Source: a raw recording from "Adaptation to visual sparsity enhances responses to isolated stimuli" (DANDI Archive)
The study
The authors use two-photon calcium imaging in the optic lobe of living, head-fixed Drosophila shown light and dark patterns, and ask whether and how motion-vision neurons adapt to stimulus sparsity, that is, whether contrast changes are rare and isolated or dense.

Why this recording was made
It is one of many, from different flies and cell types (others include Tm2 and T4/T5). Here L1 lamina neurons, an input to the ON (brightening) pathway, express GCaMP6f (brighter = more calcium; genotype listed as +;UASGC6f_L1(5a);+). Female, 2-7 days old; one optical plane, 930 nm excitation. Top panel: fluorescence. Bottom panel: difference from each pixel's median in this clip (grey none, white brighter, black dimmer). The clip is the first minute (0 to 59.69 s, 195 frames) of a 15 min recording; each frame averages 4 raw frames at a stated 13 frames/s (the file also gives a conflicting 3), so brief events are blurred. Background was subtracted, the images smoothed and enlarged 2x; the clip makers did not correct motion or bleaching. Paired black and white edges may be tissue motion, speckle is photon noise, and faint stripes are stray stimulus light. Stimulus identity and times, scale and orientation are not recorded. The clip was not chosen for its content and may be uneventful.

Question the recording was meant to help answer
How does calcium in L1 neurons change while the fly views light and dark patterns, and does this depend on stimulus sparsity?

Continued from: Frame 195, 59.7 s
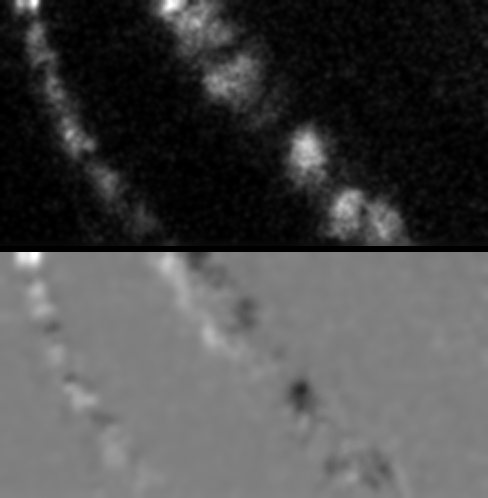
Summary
L1 neurons carry photoreceptor signals, one visual column each, into the medulla. From other work, light-evoked histamine hyperpolarizes them, while darkening depolarizes them and raises terminal calcium; their glutamate inhibits ON-pathway cells (PMC6845231). Here GCaMP6f shows two rows of L1 processes, probably layers M1 and M5. The thin strand responds to light with the expected sign. Photon noise from stray stimulus light reveals darkness to about 4 s, seven roughly one-second flashes to about 17 s, darkness to about 21 s, an intermediate level to about 57.8 s, then darkness again. The strand is about 24% brighter in the dark than in the light of the flashes, peaking every 2 s from 5.2 to 17.5 s. Its signal declines in the following darkness, dips at light-on near 21.5 s and jumps 29% at light-off at 58.2 s. Under steady overall light, brief rises near 27, 40, 47 and 56 s run along the strand from column to column, with slow declines between the later ones. The plump terminals respond weakly at most. Separate medulla movements, largest near 0.6, 22.2 and 26–30 s, dominate the plump row.

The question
This movie answers the first part and not the second. Calcium in the thin strand of L1 rises on darkening and falls on brightening: it runs opposite to inferred stray light from 5.2 to 17.5 s and again at 58.2 s, does not follow the tissue shifts, and has the same timing in two other L1 flies but not in a T4/T5 recording. Responses also occur to what are probably local features under steady mean light. Whether they depend on sparsity is untested, because the pattern after 21.5 s is unknown and sparse and dense periods cannot be told apart. The flash responses show no clear decline over seven repeats, and the slow fall in steady darkness shows only L1's ordinary transient-then-sustained response. An answer needs the stimulus record and matched contrast steps within sparse and dense periods.

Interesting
First, the strand's rises near 27 and 56 s run from the cluster end to the far end, and those near 40 and 47 s run the other way, while flashes raise all columns together. A dark edge or object moving back and forth over neighbouring columns is the likely cause. Confidence is moderate, since each sweep lasts only two or three frames. Faster imaging with receptive fields mapped column by column would test it.

Second, the plump terminals change by 4% or less during flashes that change the strand by 24%, and the corresponding row is also weaker in two other L1 flies. L1 may handle calcium differently in its two layers, although both have been found to respond to flashes (PMC6845231), or the plump row may carry more fluorescence that does not change. Confidence is high in the difference, low in its cause. Volumetric imaging of the same cells in both layers during flashes, with a red reference, would separate these.

Third, a diffuse glow beyond the plump terminals appears near 28, 39.7, 47.5 and 57 s, following the strand when sweeps run to the far end and leading it when they run back. It fades smoothly as the screen goes dark at 58.2 s, and another L1 fly has it too. It is probably out-of-focus fluorescence from columns farther along the path. Confidence is low. Blocking the laser while the stimulus plays would exclude stray light, and moving the focal plane would show its source.

